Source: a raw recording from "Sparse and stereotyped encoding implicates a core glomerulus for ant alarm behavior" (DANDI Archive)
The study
The authors image odour-evoked calcium signals in the antennal lobe, the brain's first smell centre, of living clonal raider ants (Ooceraea biroi). They ask how alarm pheromones are represented across glomeruli and how alike this is between individuals. General odorants and paraffin oil (negative control) were also tested.

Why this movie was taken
It is one of many recordings, from the general odorant set; the same ant was also recorded with other stimuli. A 55-day-old worker received 48% ethylpyrazine from 2.3 to 7.3 s. GCaMP6s, driven by ObirOrco-QF2 in olfactory sensory neurons, brightens as calcium rises in their axons. Right lobe; up lateral, right anterior, though the picture may be rotated or mirrored. Left panel: fluorescence, dim planes brightened. Right panel: rise over the first two volumes, black 0% or less to white +321%; falls are not shown. Two-photon, 40 volumes about 1.2 s apart, 0 to 47.18 s; 0.385 µm per pixel, each panel about 148 µm wide. Each frame is a maximum projection of 8 of 33 planes (35-140 µm deep), so depths overlap. Sideways shifts were cancelled; bleaching and depth drift were not, and movement can cause speckle, patches or bright edges on the right. No glomerulus is labelled.

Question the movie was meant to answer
Does calcium in the sensory axons change around the ethylpyrazine stimulus and, if so, where, when and for how long?

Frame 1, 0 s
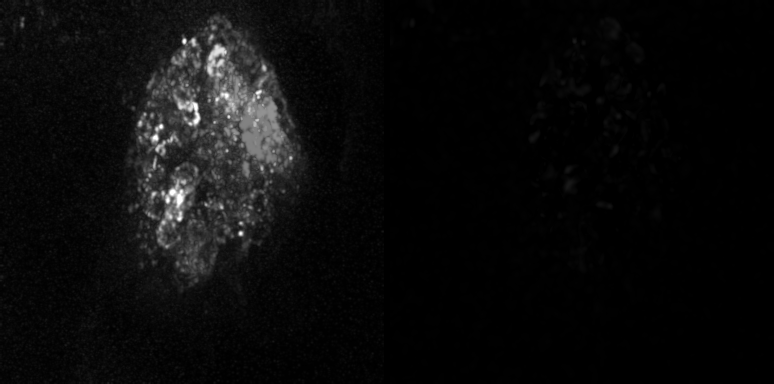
Before any odour arrives, the sensory axons in this ant's antennal lobe are at baseline. Olfactory sensory neurons in the antenna send their axons here, and in insects generally those sharing a receptor converge on one glomerulus. There they release acetylcholine onto projection neurons, which carry the signal to higher brain centres, and onto local interneurons, many of them inhibitory. An odorant that opens receptor-Orco channels makes the neurons spike, and calcium then enters their terminals. GCaMP6s reports that presynaptic calcium, not the activity of downstream neurons.

The labelled axons fill a tapered lobe with sharply delimited neuropil. Several bright rings and arcs probably mark glomerular rims, where sensory terminals concentrate in other Hymenoptera. Resting brightness also depends on indicator level and axon density, so the bright spots need not be active; one uniform patch toward the presumed anterior side looks clipped, so rises there could be hidden.

The rise map is almost empty, with only faint flecks across the lobe, as expected because this volume helps define the baseline; the flecks are probably noise or slight movement. Ethylpyrazine, starting at 2.3 s, will test whether calcium rises in a few glomeruli, in many, or in none, and how long any rise outlasts the odour.

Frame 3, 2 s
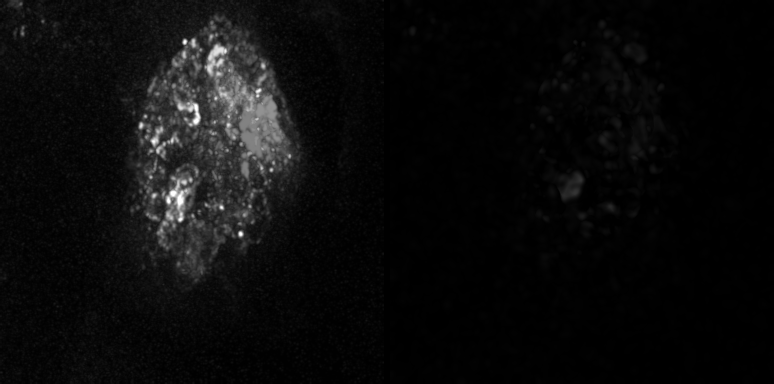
The sensory terminals show no convincing odour response yet. This third volume, the first outside the baseline, starts at about 2.4 s, only about 0.1 s after the odour valve is due to open, so little or no ethylpyrazine has probably reached the antenna. In later work with this preparation the first five volumes served as baseline because responses had typically not yet appeared (PMC11265976).

The rise map does show one compact patch about 10 µm across, roughly the size of a single glomerulus, in the posterior and medial part of the lobe by the nominal orientation. It overlaps the ring and bright axon cluster seen at rest, and its rise is modest, about 40-50% at its brightest. Axons sharing one receptor could in principle be starting to fire, but movement is the better reading: the lobe's texture changed at 1 s and then only partly returned, so the brain is probably shifting in depth, and the same patch appears at the same moment in this ant's isopropanol recording. A calcium response should grow in one place while the odour continues; movement should flicker with the lobe's texture.

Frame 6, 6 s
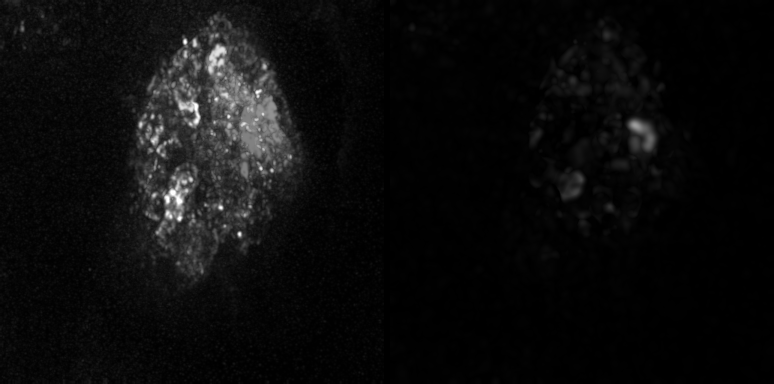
Sensory axons on the presumed anterior side of the lobe are now loading calcium, the first convincing odour response. After little change at 4 s, two small spots rise at 5 s. By 6 s, with the odour still on, they have strengthened and joined into a smooth hook about 11 µm across, well over 100% above baseline, with a dimmer lobe inside it. Growth in one place over successive volumes fits terminals filling with calcium as their neurons fire, blurred by slow GCaMP6s kinetics. The hook could be the axon-rich rim of one glomerulus or two or three neighbours. The lag of about 2.5 s after valve opening probably includes odour delivery; a response in the matching part of the lobe begins in the same volume in this ant's other ethylpyrazine recording.

The hook lies over the patch that looked clipped, so that patch did not hide it; its axons may sit at another depth.

The posterior-medial patch behaves differently: it dimmed from 2 to 5 s and brightens only at 6 s, alongside faint flecks elsewhere. Movement in depth probably explains it.

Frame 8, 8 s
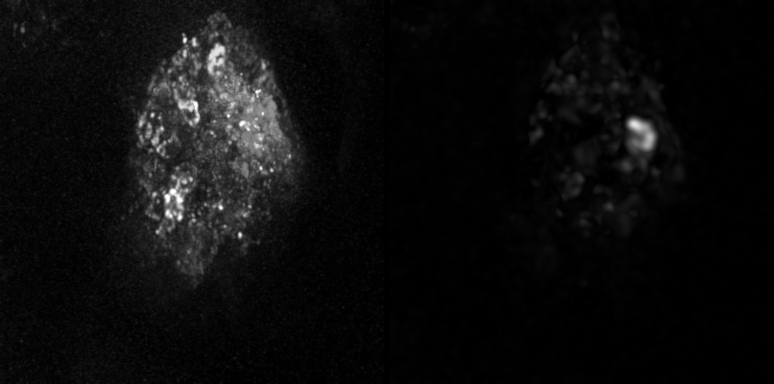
The same sensory terminals are still gaining calcium, and the rise now outlasts the nominal odour pulse. The anterior hook strengthens at 7 s and again at 8 s, well over 200% above baseline at its brightest. This last volume begins about 1 s after the valve was due to close. Residual odour, delayed delivery or continued firing could sustain the rise, and slow GCaMP6s kinetics would blur its end; the movie cannot separate these.

The dim inner lobe brightens too, so the hook is becoming a nearly closed ring. Axons around a glomerulus's rim and in its interior may be loading at different rates, or a neighbouring glomerulus may have joined later; the projection merges these possibilities.

Faint spots just medial to the hook about double between 7 and 8 s, to roughly 50% above baseline at their brightest. A second, weaker group of terminals may be starting to load there, but one volume cannot settle it. The posterior-medial patch fades slightly over the same volumes, as movement would allow and a growing response would not. So far the clear response is confined to perhaps one to three glomeruli.

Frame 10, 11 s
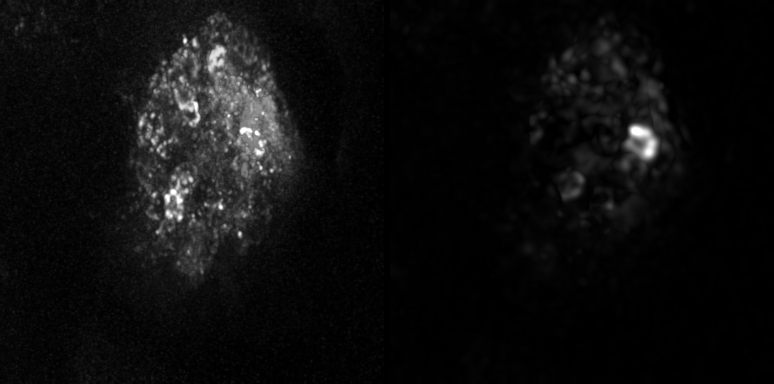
Sensory terminals in the anterior cluster keep loading calcium more than 3 s after the nominal end of the odour. The response reaches the top of the rise scale (+321%) at two points by 11 s, so its peak there may be hidden, and bright spots now stand out in the fluorescence too. The weaker centre separates from the rim into a ring about 12 µm across, which favours one glomerulus with terminals concentrated around its edge, though close neighbours remain possible. A rise this late is more than slow GCaMP6s decay; lingering or delayed odour, or continued firing, is probably still driving calcium entry.

The posterior-medial patch now forms its own ring, brighter at 10 s and holding at 11 s. It looks like a second responding glomerulus, but it brightens as the resting axon pattern departs further from its 0 s form, and a matching ring comes and goes with such changes in this ant's isopropanol recording. Movement bringing another glomerulus's axon-rich rim into the sampled depths is therefore the likelier cause.

Diffuse speckle also grows along the lateral and anterior lobe while the anterior ring shifts slightly, so movement probably explains that too.

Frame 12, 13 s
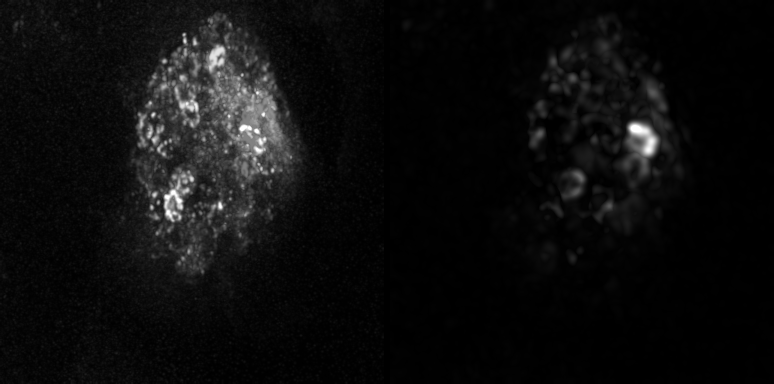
The calcium response in the anterior glomerulus has reached a plateau about 5 s after the nominal end of the odour. Its ring stays at the top of the scale at 12 s; by 13 s the lateral end is still there, while the medial end has dimmed slightly. Calcium entry probably now roughly balances clearance in these terminals, although clipping could hide further change at the brightest point.

Just medial to it, the faint spots of 8 s have grown into a dim ring about 10 µm across, up to about 100% above baseline. In this ant's isopropanol recording, axons at this place gave a clearer ring-shaped rise that peaked at 8 s and then decayed, so an odour-responsive glomerulus lies here. Its axons are probably loading late and weakly now, perhaps because their receptor is less sensitive to ethylpyrazine, although a depth shift may contribute.

The posterior-medial ring persists and sharpens, but ring-shaped axon clusters also sharpen in the raw fluorescence at 13 s, and new flecks rise along the posterior edge and medially. The brain has probably shifted further in depth, which explains that ring better than an odour response.

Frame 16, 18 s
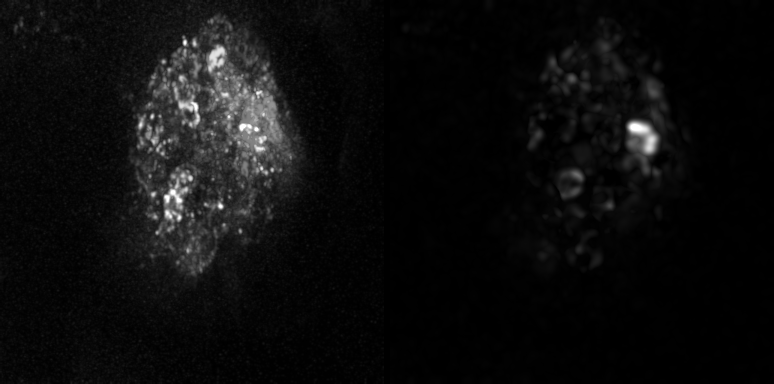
Sensory terminals in the anterior glomerulus still hold high calcium about 11 s after the nominal end of the odour, with only a slight decline. The lateral part of the rim stays at the top of the scale throughout, so a slow fall there could be hidden, while the anterior-medial part holds until 17 s and dims modestly at 18 s. GCaMP6s decay alone should have shown a clearer fall by now. Lingering odour, sustained firing or slow calcium clearance could keep the terminals loaded.

The weak neighbour just medial to it fades from a ring to a broken arc, suggesting a smaller response that is ending, or axons drifting out of the sampled depths.

The posterior-medial ring stays in place and nearly steady until 17 s, but so does the displaced axon texture of the lobe, so this steadiness is what a held displacement would produce and does not show a second response. At 18 s the ring dims slightly as resting axon clusters beside it change texture, and a faint new ring appears near the lobe's medial tip as posterior flecks fade.

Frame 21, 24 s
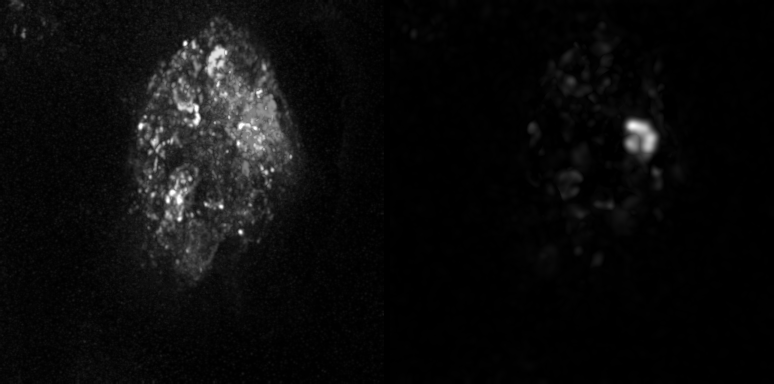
The anterior glomerulus's sensory terminals keep their calcium high until 23 s, about 16 s after the nominal end of the odour. The lateral rim stays at or near the top of the scale and the anterior rim falls little, so sustained input or slow clearance probably continues, beyond what GCaMP6s decay alone would explain.

The weak neighbour just medial to it fades by roughly two-fifths between 19 and 23 s, while flecks elsewhere stay almost constant. That supports a small response ending as its terminals clear calcium, rather than movement alone.

At 24 s the whole lobe changes in one volume. The resting axon clusters change texture and the flecks fade nearly everywhere, so the brain has probably shifted in depth, back toward its baseline position. Part of the anterior rim's dimming, and the brighter inner lobe now cut off by a dark cleft, may therefore be other axons entering the sampled planes. Still, the anterior rise survives the shift, which supports a real calcium signal.

The posterior-medial ring dims at 19 and 21 s, recovers by 22 s, then breaks up at 24 s along with the flecks, as expected if displacement produced it. The medial neighbour nearly vanishes in the same volume.

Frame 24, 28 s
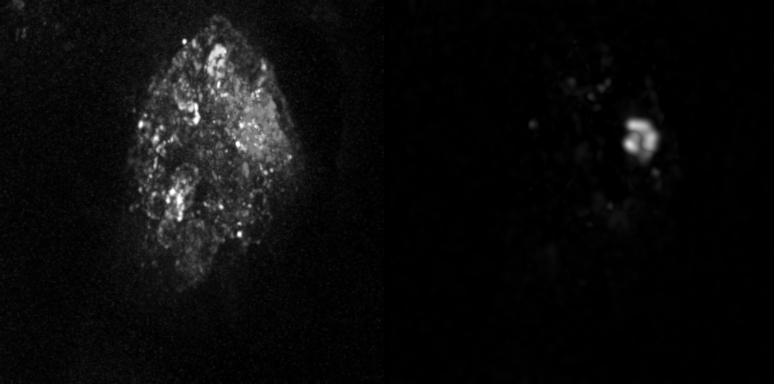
The anterior glomerulus's sensory terminals remain strongly loaded with calcium about 21 s after the nominal end of the odour, while most other apparent rises disappear. The lateral rim rebounds at 25 s, then fades at 27 and 28 s to below the top of the scale, and its bright terminals also dim in the fluorescence.

The inner, posterior-medial part instead brightens and now matches or exceeds the rim, so that the rise averaged over the whole site hardly changes, at about 165-175%. Opposite changes that cancel probably mean that a different mix of axons now lies in the sampled depths, rather than calcium clearing from the rim; later loading of the inner axons, or of a neighbouring glomerulus, is a less likely alternative.

Flecks return across the lobe at 25 s and nearly vanish by 28 s, as the resting axon pattern comes back close to its 0 s form. The anterior rise survives this, making it the most secure response. The posterior-medial ring falls to almost nothing at that depth, so movement explains it much better than a second response. One small spot farther medially, beyond the faded neighbour, also stays about 60-70% above baseline. A few axons there may be responding too, but it is too small to assign to a glomerulus.

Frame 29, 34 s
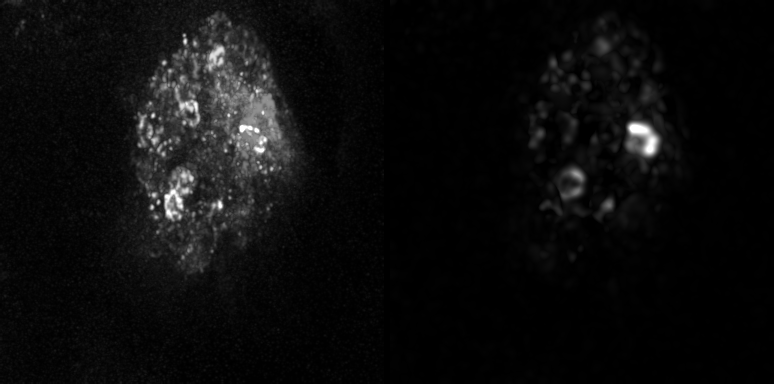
The anterior glomerulus's sensory terminals are still heavily loaded with calcium about 27 s after the nominal end of the odour. The lateral rim regains brightness from 29 s and reaches the top of the scale by 31 s, the anterior rim follows by 34 s, and their bright terminals return in the fluorescence.

The inner, posterior-medial part fades as the rim recovers, so the sampled depth has probably drifted from one set of axons back to another. Renewed firing in the rim axons is possible, but no second odour pulse is described.

At 34 s the resting axon clusters change shape across the lobe, and in that same volume the posterior-medial ring and widespread flecks return. A ring that reappears so abruptly, this late and with the whole lobe, is best explained by movement. The anterior response persists in both states, though its true decay remains hidden by drift and clipping.

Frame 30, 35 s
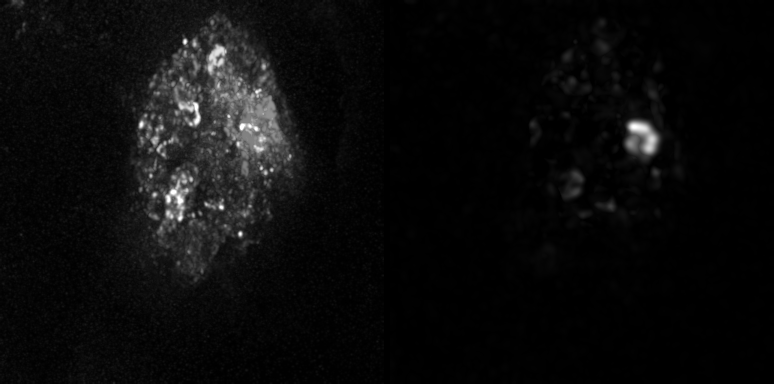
The sensory terminals of the anterior glomerulus remain heavily loaded with calcium about 28 s after the nominal end of the odour, but this volume does not show whether they have begun to recover. The lateral rim is still near the top of the scale, while the anterior rim dims and the inner, posterior-medial part brightens slightly. Such opposite changes within about 1.2 s probably mean that a different mix of axons lies in the sampled depths. Some real decline in the rim is possible.

The rest of the lobe supports movement: resting axon clusters change texture again, the posterior-medial ring loses much of its brightness, and flecks fade widely, largely undoing the 34 s change. The anterior rim's peak at 34 s was therefore probably at least partly a depth effect, not renewed calcium entry. The brain may be moved by muscle or haemolymph pulsation, though neither is visible here. The long-lasting response is still secure only in this one anterior site.

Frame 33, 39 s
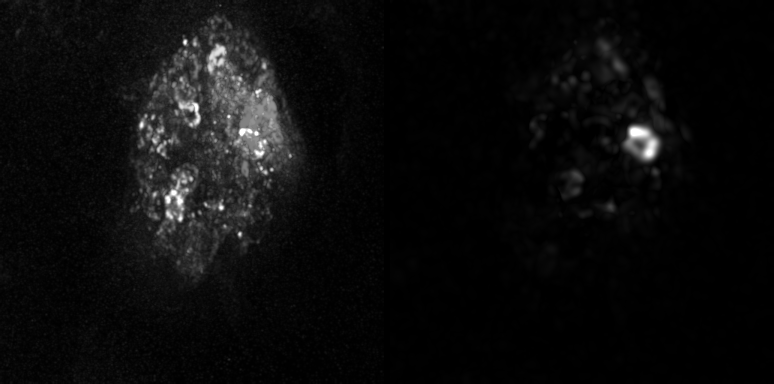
The anterior glomerulus's sensory terminals still hold high calcium about 32 s after the nominal end of the odour, with no convincing recovery. The lateral rim stays near or at the top of the scale throughout, and the anterior rim brightens at 36 s, dips at 38 s and brightens again at 39 s. Bleaching would only lower the signal, so it cannot explain this persistence; lingering odour, continued firing or slow calcium clearance remain possible.

At 39 s the inner, posterior-medial lump gives way to a thin wall around a dark centre, restoring the closed ring seen at 11 s. The lump and ring are probably different depths through one glomerulus with terminals concentrated at its rim, though a close neighbour could still supply the lump.

The posterior-medial ring dims at 36 and 38 s, then returns at 39 s with flecks across the lateral and anterior lobe. This repeated pairing again favours movement over a second odour response.

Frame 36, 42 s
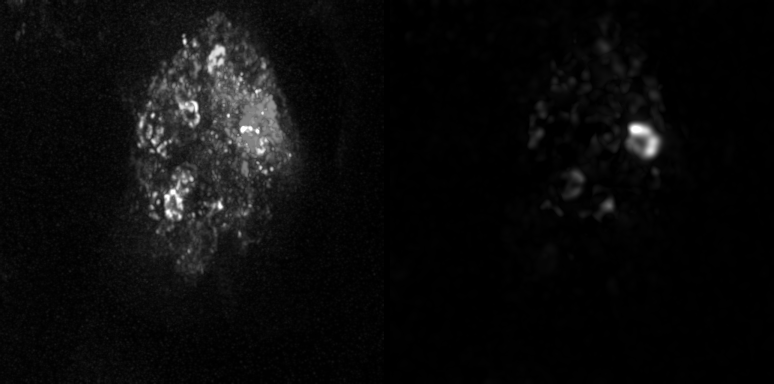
The anterior glomerulus's sensory terminals remain heavily loaded with calcium about 35 s after the nominal end of the odour, though part of the rim may be starting to recover. The lateral rim stays at the top of the scale, which could hide a decline there, while the anterior-medial rim dims modestly from 39 to 42 s. The ring keeps its closed shape and dark centre throughout, so this fading is less obviously a depth effect than the earlier swaps between lump and ring. Slow calcium clearance could explain it, but bleaching or slight drift could too, and earlier dips reversed.

The posterior-medial ring brightens and fills in at 40 s, dims at 41 s and partly recovers at 42 s, broadly in step with flecks elsewhere. At 42 s new flecks also rise along the posterior edge as resting axon clusters change texture there. Movement therefore still explains these better than late odour responses.

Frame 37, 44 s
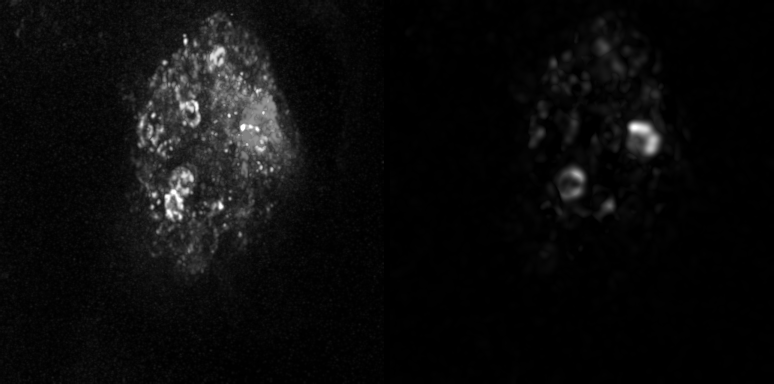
The anterior glomerulus's sensory terminals still hold high calcium about 36 s after the nominal end of the odour, and any recovery remains slight. The lateral rim's brightest point stays near the top of the scale, while the anterior rim dims a little more and the posterior-medial wall thins into a dim interior. The anterior rim's fading since 39 s fits slow calcium clearance, but because the ring changes shape here, part of it is probably a depth change.

The posterior-medial ring brightens sharply in one volume into a nearly closed ring about 10 µm across. A matching ring of axons becomes clearer there in the fluorescence, resting clusters elsewhere change shape, and flecks rise across the lateral lobe. Brain movement carrying the axon-rich rim of another glomerulus into the sampled depths therefore probably explains it. A late calcium rise in those axons cannot be ruled out, but the ring's repeated reversals argue against an odour-locked response.

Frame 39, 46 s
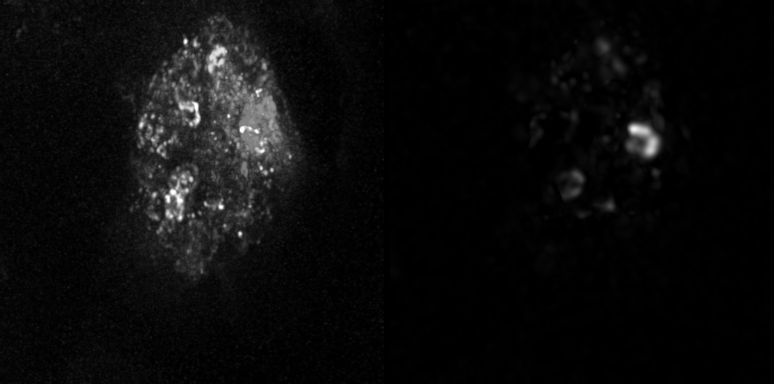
The anterior glomerulus's sensory terminals are still strongly loaded with calcium about 39 s after the nominal end of the odour, so any recovery remains far from complete near the end of the recording. The lateral rim slips slightly below the top of the scale while the anterior rim holds nearly steady, and a dim posterior-medial lump returns beside a dark centre. Slow calcium clearance may have begun in the lateral rim axons, but bleaching or depth drift could produce so small a fall. What sustains the calcium remains unresolved.

The posterior-medial ring holds at 45 s, then loses much of its brightness in one volume at 46 s. Flecks fade along the lateral lobe at the same time, and resting axon clusters open or break into spots. That shared reversal again favours brain movement over calcium clearance in a second responding glomerulus, leaving the anterior site as the only secure response.

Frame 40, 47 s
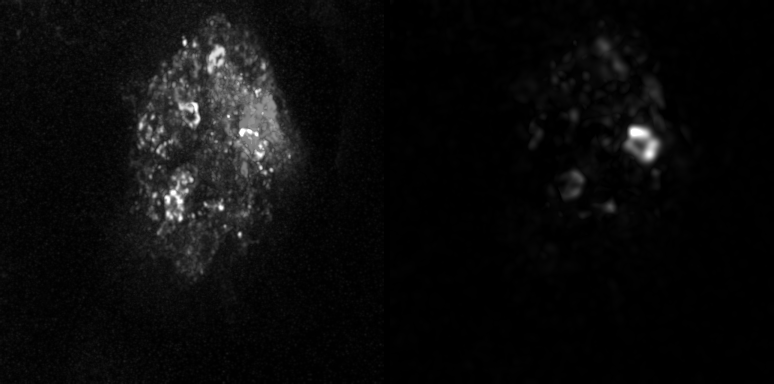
The recording ends with the anterior glomerulus's sensory terminals still heavily loaded with calcium, about 40 s after the nominal end of the odour. The lateral rim returns to the top of the scale and the anterior rim's medial end brightens, so the dip I tentatively linked to clearance at 46 s was probably depth drift or flicker. The inner lump again gives way to a thin wall closing a ring around a dark centre. A resting axon cluster elsewhere also closes into a ring as faint flecks rise laterally and anteriorly, so a depth shift probably explains much of this change.

The posterior-medial ring stays dim, as it has whenever movement is small. Overall, calcium rose securely in one anterior site, probably one glomerulus, from about 5 s, plateaued by 12 to 13 s and never returned to baseline: averaged over the site, it is still about 170% above baseline, against about 200% at the plateau. A medial neighbour probably gave a weaker response that ended. Lingering odour, prolonged firing or slow clearance could each sustain the anterior calcium; this movie alone cannot separate them or show whether the rise is specific to ethylpyrazine.

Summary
Olfactory sensory neurons carry odour signals from the antenna to glomeruli, where calcium entering their terminals drives transmitter release. GCaMP6s reports that presynaptic calcium. At 0 s the rise map was nearly empty. From about 5 s, roughly 2.5 s after the nominal odour onset, calcium rose at one anterior site. It grew into a hook by 6 s and a ring about 12 µm across by 11 s, probably the axon-rich rim of one glomerulus. It reached the top of the scale by 11 s, plateaued by 12-13 s and was still high at 47 s, averaging about 170% above baseline against about 200% at the plateau.

A dim medial neighbour rose from about 8 s to 13 s, faded between 19 and 23 s and nearly vanished at 24 s; it was probably a weaker second response. A posterior-medial ring came and went with lobe-wide texture changes, and did the same in this ant's isopropanol recording, so brain movement probably explains it. The anterior ring also changed shape with depth. However, it persisted at 28 s, when the resting axon pattern looked much as it did at 0 s and the posterior-medial ring was gone, so displacement alone is an unlikely cause.

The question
Largely answered for where and when, but not for how long. Calcium in sensory axons rose around the stimulus, securely at one anterior site, probably one glomerulus (0 s against 6, 11 and 28 s). The rise began about 5 s, during the odour, and continued to the last volume, about 40 s after its nominal end (39 and 47 s), so its full duration is unknown. Companion recordings strengthen the link to the odour. In the same ant's other ethylpyrazine recording, a ring in the matching anterior region also rose at about 5 s and was still high at 47 s. With isopropanol, this site rose no more than about 40%, apparently with movement, and ended at baseline. No paraffin-oil recording was compared. The peak is uncertain because the scale clips, and depth drift obscures any decay. The medial neighbour is probable; a small spot beyond it also stayed raised, but is too small to assign. Falls are not shown and only eight planes are projected, so suppression or responses elsewhere could be missed.

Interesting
1. Calcium stayed high about 40 s after the odour, longer than GCaMP6s decay alone should allow. In flies, most comparable axon signals fell quickly after the odour and reached baseline within 20 s (PMC5960692). The medial neighbour's isopropanol response did return to baseline by the end of its recording, so this ant's terminals can clear calcium. Lingering ethylpyrazine, continued firing or slow clearance in these axons could explain the difference. I am confident of the persistence, not the cause. Photoionisation measurements at the antenna, lower doses, longer recordings and antennal nerve recordings would help.

2. The responding glomerulus often appeared as an uneven ring with a dark centre, but sometimes with an inner lump that brightened as the rim dimmed. Terminals may concentrate at its rim, as in hornets, where sensory axons penetrate a glomerulus's outer cortex (PMC5469875), with different axons at different depths. I am moderately confident; two adjoining glomeruli are possible. Single-plane stacks, a calcium-insensitive axon label and synaptic staining would test this.

3. The medial neighbour rose late and weakly, then faded while the main ring persisted. The same place gave an earlier, stronger and also fading ring to isopropanol, so its axons probably carry a receptor that answers both odours but ethylpyrazine less well. My confidence is moderate, because depth drift overlaps its end. Repeated trials at several concentrations with depth correction, alongside paraffin oil, would test it.

